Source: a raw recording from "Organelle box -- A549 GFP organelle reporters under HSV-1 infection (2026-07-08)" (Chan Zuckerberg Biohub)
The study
Live A549 human lung adenocarcinoma cells, each well carrying one GFP-tagged organelle marker, are left uninfected or infected with mCherry-tagged herpes simplex virus 1 (HSV-1) at MOI 3 and imaged on a spinning-disk confocal every 3 h.

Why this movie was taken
It is one field of the uninfected control, well D2, among 18 control and 32 infected fields with this marker; it was not chosen for what it shows and may be uneventful. Top left: GFP-tagged TOMM20 (mitochondrial outer membrane), a maximum projection that may not span the whole cell depth. Top right: label-free phase, one plane, reconstructed from brightfield. Bottom left: the virus's mCherry channel, one plane; no virus was added here. Bottom right: Hoechst (DNA), one plane. Seven frames, at 0, 3, 6, 9, 12, 15 and 18 h after virus was added to the infected wells; 0.351 µm per pixel. Fluorescence is shown with gamma 0.7 at fixed contrast, and the brightest parts can saturate. Bleaching, drift and focus are not corrected. Cells can move, divide or detach unseen between frames.

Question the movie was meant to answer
Without virus, what do the mitochondrial marker, nuclei and cell layer look like over 18 h, for comparison with infected wells?

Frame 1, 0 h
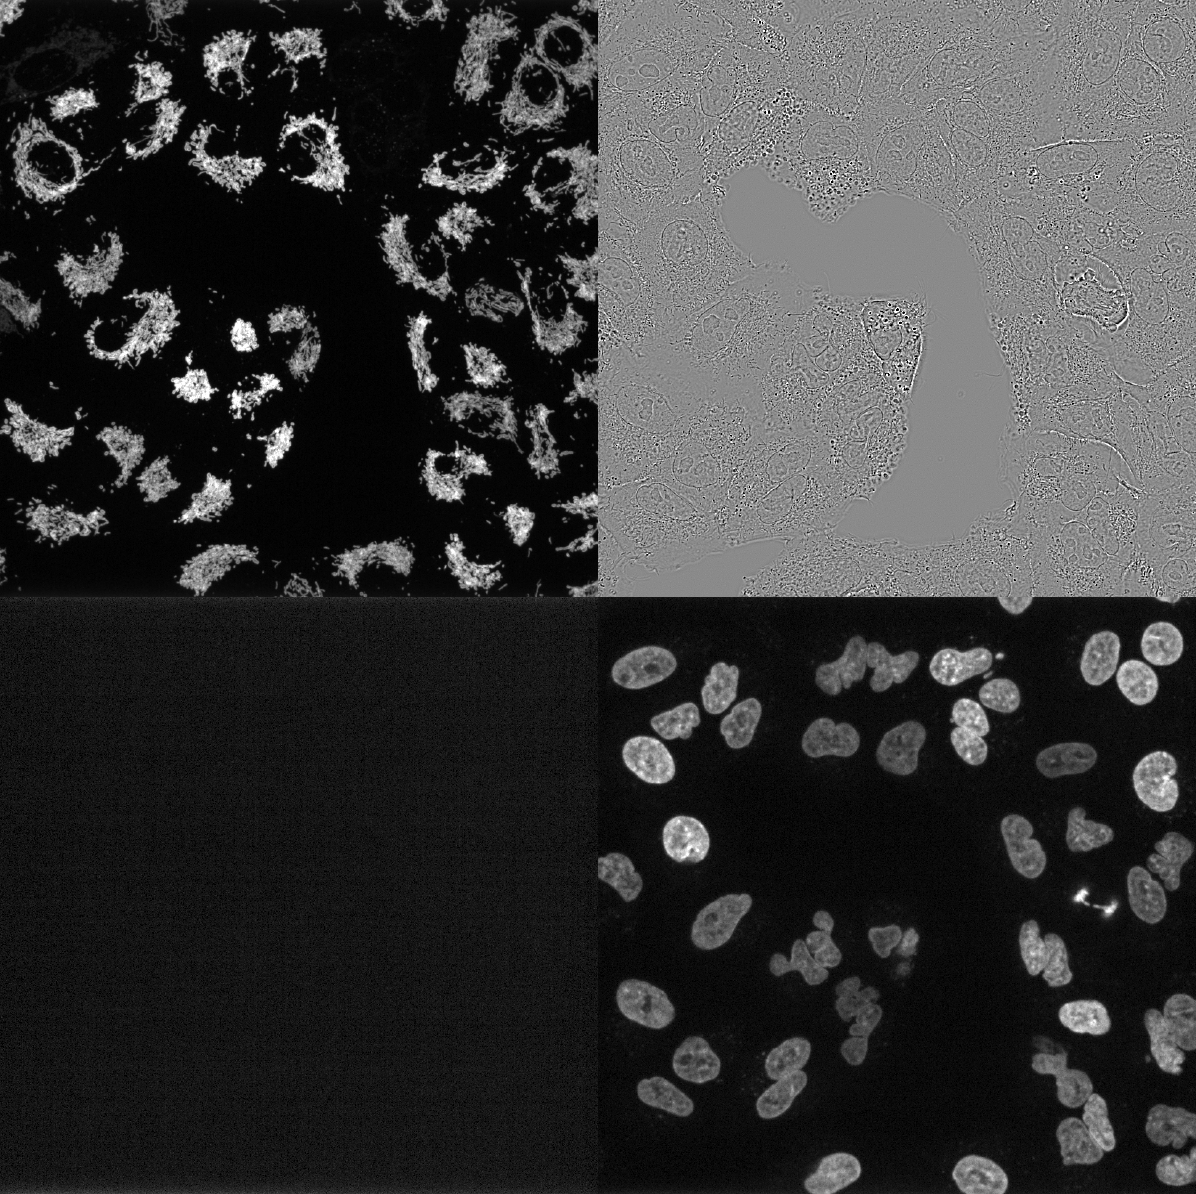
A549 cells are lung adenocarcinoma cells that grow as a flat epithelial sheet, crawling into free space and dividing roughly once a day. TOMM20 belongs to the TOM complex, which imports nuclear-encoded proteins into mitochondria, so its GFP tag outlines the outer membrane of a network that motors move along microtubules and that fission and fusion remodel. In other work, HSV-1 elongates mitochondria and gathers them near the nucleus (PMC11045090); this uninfected well shows how much change occurs without virus.

At 0 h the sheet is nearly confluent around one large cell-free gap of about 5,000 square µm, with a smaller one cut off by the lower margin of the field. Bordering cells could migrate across these free edges. Most cells hold their mitochondria as dense crescents of short rods and threads on one side of the nucleus, while a few surround it completely. This polarity probably reflects microtubules organized near the centrosome. A few cells carry almost no TOMM20 signal, so expression is uneven. The mCherry channel contains only background.

The population is not pristine: several nuclei, including some beside the gap, are lobed or fragmented, perhaps after faulty or simply recent divisions. One cell right of the gap has two compact DNA masses joined by a strand, probably an anaphase with a chromatin bridge, though dying chromatin is possible. Its mitochondria remain thread-like, which favours division.

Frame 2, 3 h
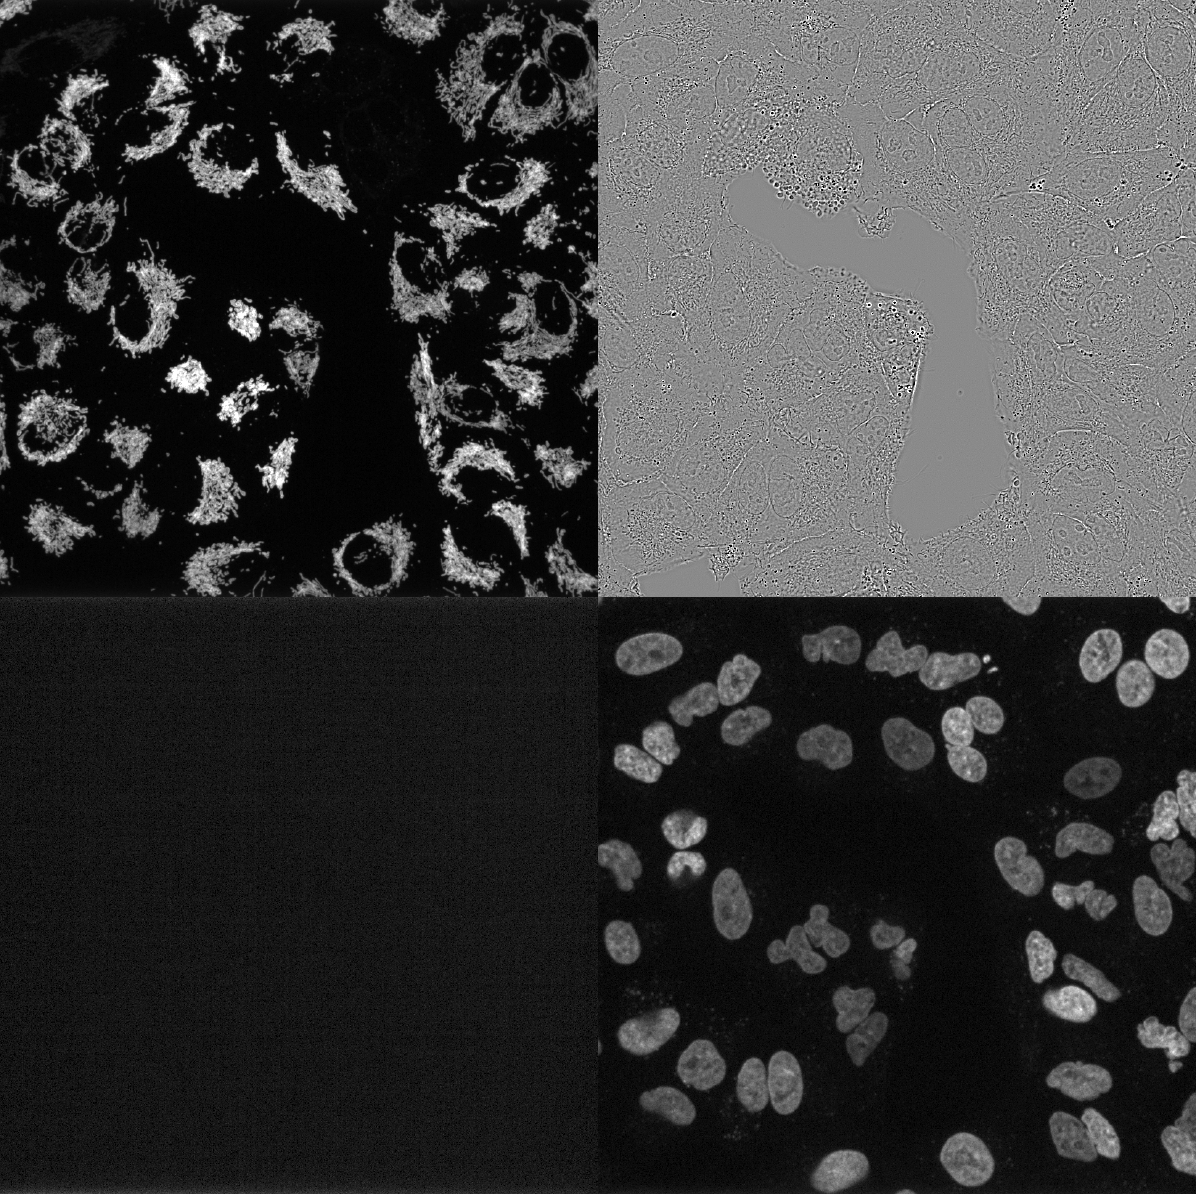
The uninfected sheet is proliferating and spreading. Left of the gap, two cells have each divided: a single large nucleus has been replaced by a close pair, and a single TOMM20 network by two smaller ones, so each daughter inherited mitochondria. A third large nucleus, at the right margin of the field, has probably also become a pair. The bridged cell right of the gap now has two small, lobed nuclei and has flattened from its rounded outline. That supports the anaphase reading over death. The lobing may come from the bridge or simply from envelopes re-forming, since some of the other new daughters are also lobed.

The large gap has lost about 30% of its area, mostly in its upper arm and lower corner, as bordering cells extended into it, probably by actin-driven lamellipodia; the small gap at the lower margin has shrunk too. A network at the large gap's right edge now stretches parallel to the border, while below the gap a crescent has become a ring around its nucleus, so mitochondrial placement shifts within hours without virus. Left of the gap, the upper pair of multilobed nuclei and the compact, bright mitochondria beside them persist, but the many-lobed nuclei just below have simplified into two plumper ones, so not all of this lobing is stable. The mCherry channel still shows only background.

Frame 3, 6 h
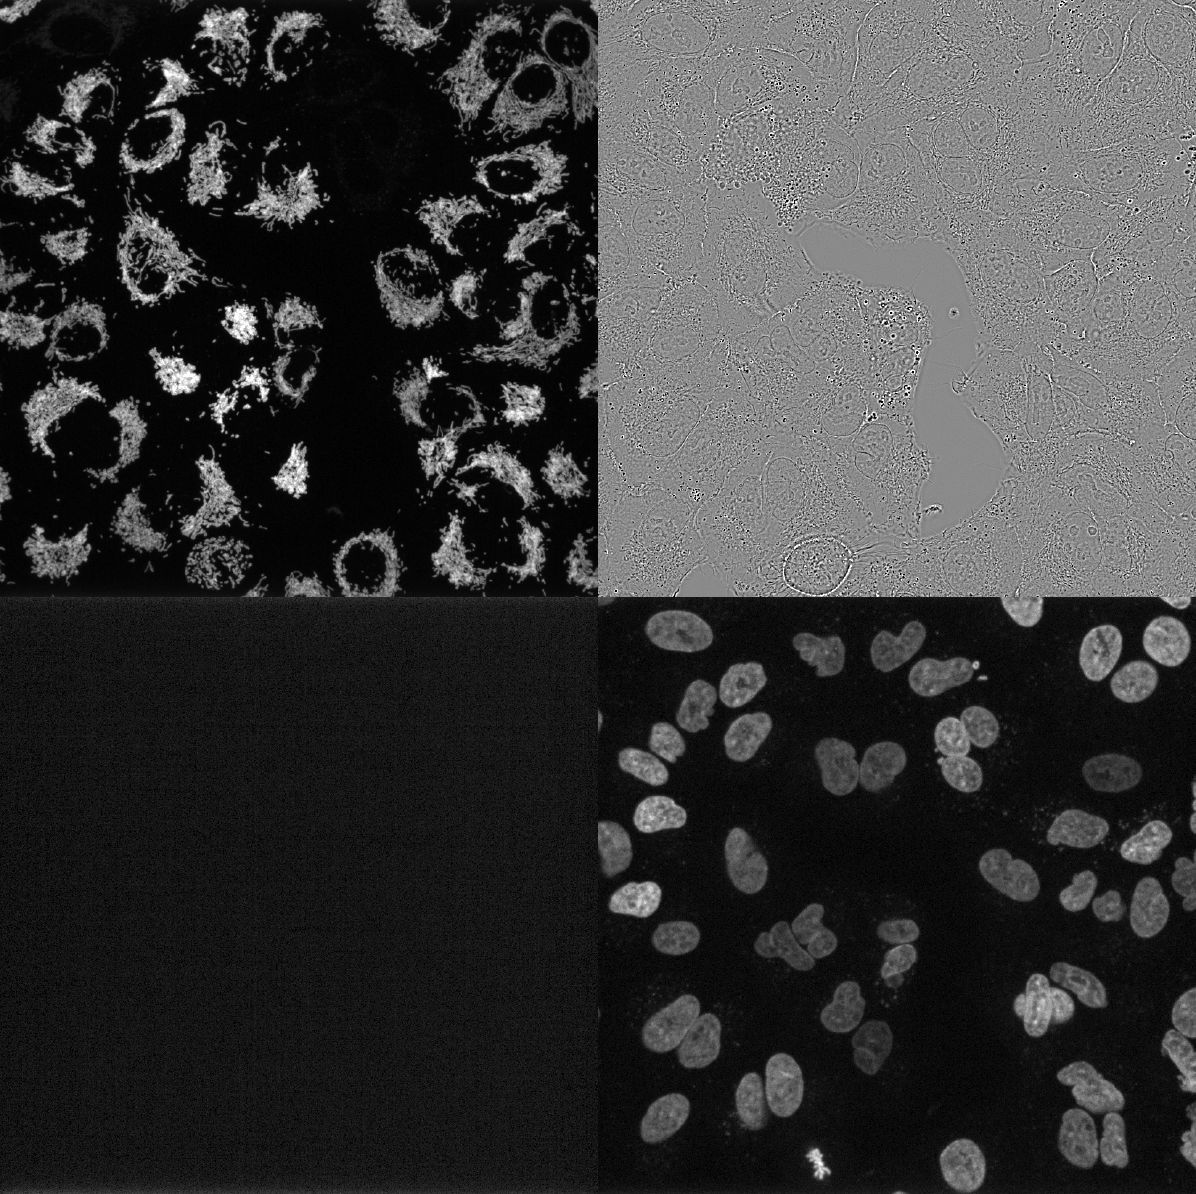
A cell at the lower margin of the field has entered mitosis. At 3 h it had an interphase nucleus and a mitochondrial crescent; its chromatin is now condensed into a ragged, plate-like mass and the cell has rounded up. Fine strands extending from one side are probably retraction fibres. Its mitochondria are short separate rods spread through the round cell. In other cells, CDK1 with cyclin B drives such fragmentation by activating the fission protein Drp1, which helps both daughters inherit mitochondria (PMC7998912). Fragmented mitochondria therefore occur here without virus.

The bridged cell's two nuclei have moved apart and become smoother, so at least part of their lobing was ordinary post-mitotic reassembly.

Bordering cells have filled the tip of the gap's upper-left arm and cut the remaining area by nearly half. At the right edge, the long border-parallel network is gone and the nearby nuclei now overlap, so that cell probably moved back over or against its neighbour. Left of the gap, the upper pair of nuclei stays multilobed, whereas the pair just below has rounded into bean shapes, much as the bridged cell's nuclei did. Those lower cells may therefore also have divided not long before 0 h. mCherry remains at background.

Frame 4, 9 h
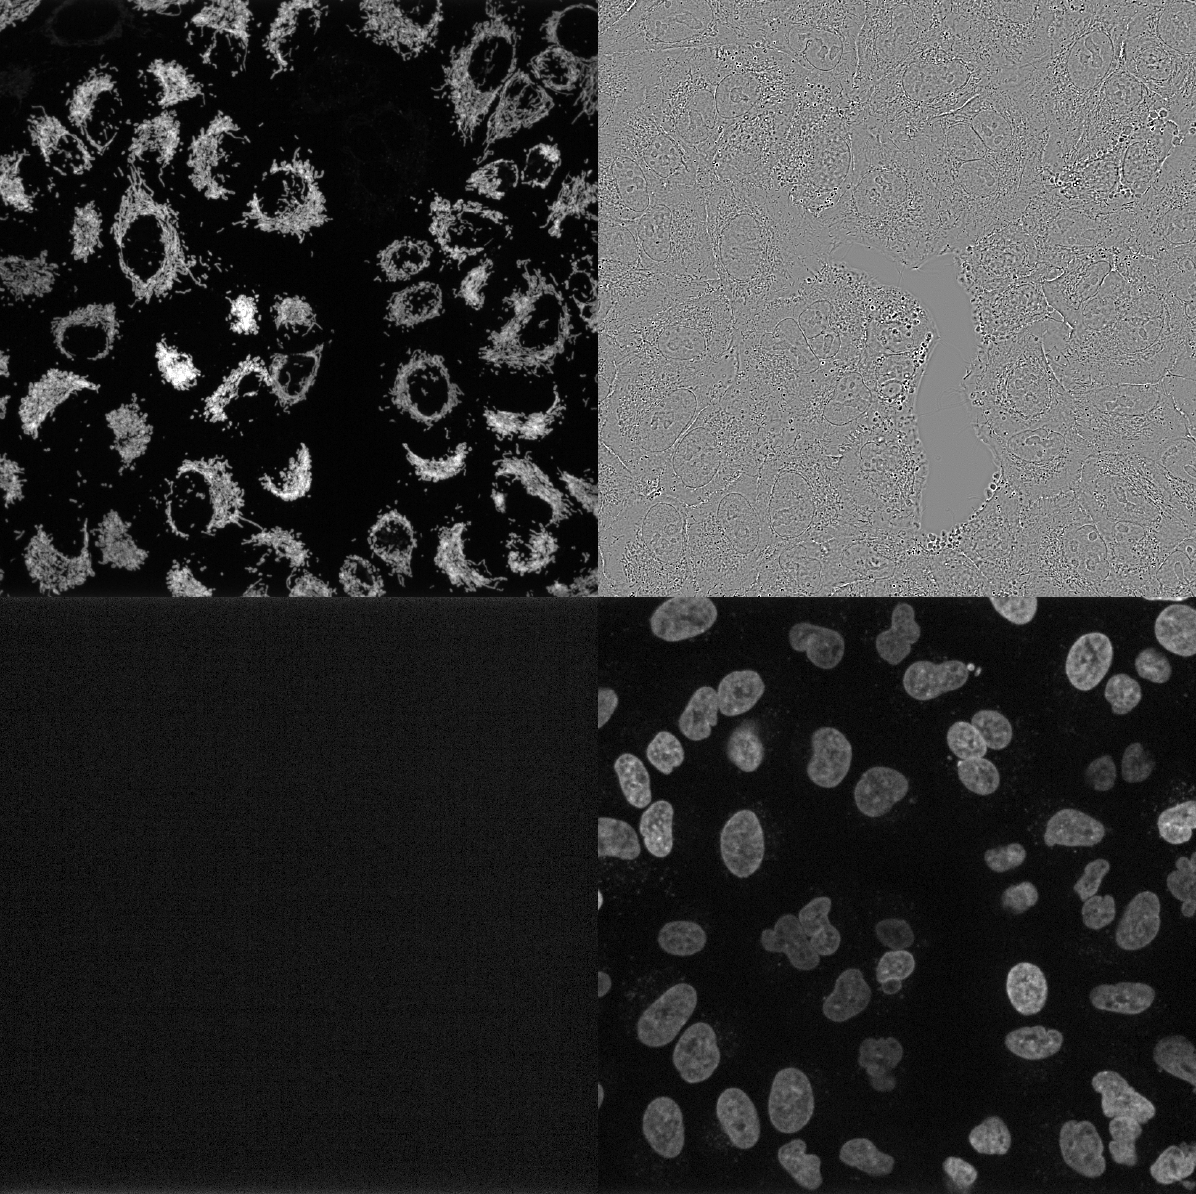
The sheet is now dividing at several sites, and the mitotic cell at the lower margin has completed its division. Its condensed chromatin is replaced by two curved interphase nuclei, and its scattered rods by two denser TOMM20 networks beside them. Mitotic fragmentation here was therefore reversible, probably because Drp1 activity falls and fusion resumes after mitotic exit.

At least four other cells divided unseen between frames: one right of the gap's upper part, two farther up on the right side, and one at the lower margin. Each left two small nuclei in place of one, each with its own network. In the pair beside the gap, both daughters already have mitochondria around the nucleus, so this arrangement can appear within 3 h of division.

At the gap's right edge, the overlapping nuclei have separated into smooth ovals, supporting crowding of neighbouring cells. The large gap narrowed by roughly another quarter, and the small gap at the lower margin has closed. Left of the large gap, the upper pair of nuclei remains lobed, and one nucleus below has become lobed again. mCherry stays at background.

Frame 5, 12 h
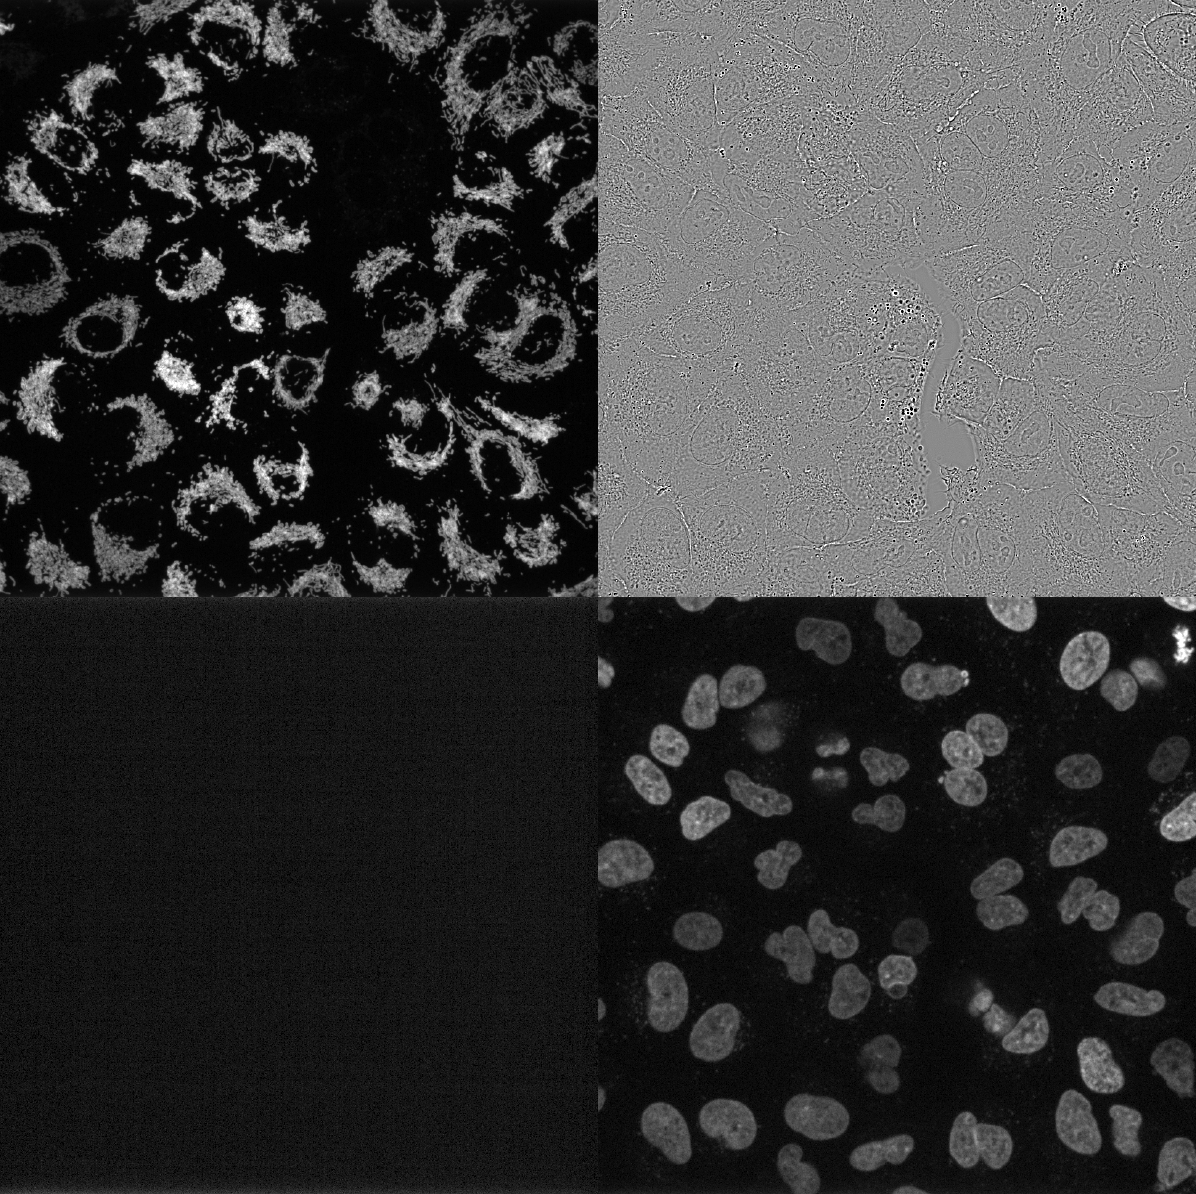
The uninfected sheet keeps dividing while it closes the gap. Above the gap, three neighbouring interphase cells have been replaced by pairs of smaller nuclei, each with its own TOMM20 network. One pair still has small, dense, parallel chromatin masses and facing networks, so it probably separated most recently. The other two have lobed nuclei, consistent with envelopes re-forming around decondensing chromatin. The cell with ring-like mitochondria at the gap's right edge has probably divided too. In the far upper right, a rounded cell with condensed, ragged chromatin is in mitosis.

The earlier daughters beside the gap's upper right now have larger nuclei, and their mitochondria have shifted from rings toward one-sided crescents, so the rings were transient.

The gap is now a narrow slit. Its right border advanced most, by roughly 5 to 20 µm, while the left border moved only about 1 to 3 µm along most of its length. The cells holding that left border are rich in granules, and one carries a small satellite nucleus beside its main one; they may migrate poorly. One row behind them, a cell's bead-like mitochondria look much as they did at 0 h, so short mitochondria can be a lasting state of an interphase cell without virus. mCherry remains at background.

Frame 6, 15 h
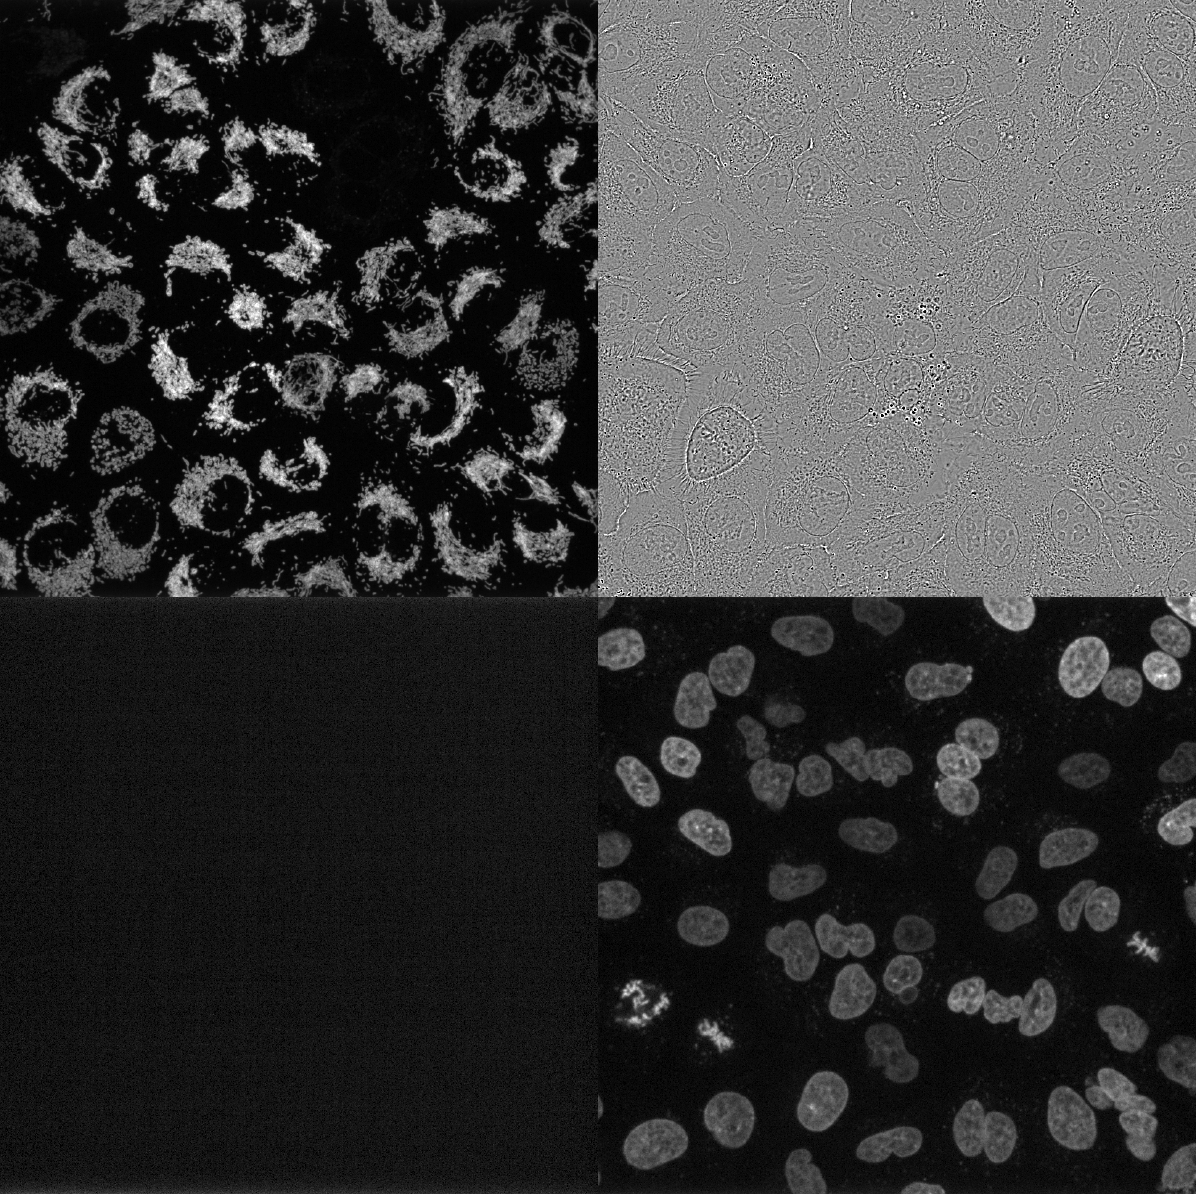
The uninfected sheet has sealed its gap: the cell-free slit is gone, and neighbouring cells now meet where clustered granules mark its former left edge. A thin, faintly ribbed, organelle-poor veil of cytoplasm covers the last opening, which fits closure by lamellipodial spreading. The multilobed nuclei one row behind that edge persist, so those cells stayed in the sheet as the gap closed.

Closure has not stopped proliferation. Three cells that were in interphase at 12 h are now in mitosis, two neighbours on the left and one on the right. The far-left cell's condensed chromosomes form an open ring, suggesting prometaphase. Its neighbour is more rounded, with a compact chromosome mass and retraction fibres. That neighbour's crescent has become scattered short rods, and the right-hand cell's ring has broken up too, while the far-left cell keeps a denser network around its chromosomes. Repetition of the 6 h pattern strengthens mitotic fission as a source of virus-free fragmentation.

The far-upper-right mitotic cell has left mitosis. Smooth interphase nuclei lie there, but only one more than its two interphase neighbours account for, so its second daughter may lie outside the field. A cell above the former gap has probably divided too, and a cluster of lobed nuclei at lower right probably reflects another unseen division. mCherry remains at background.

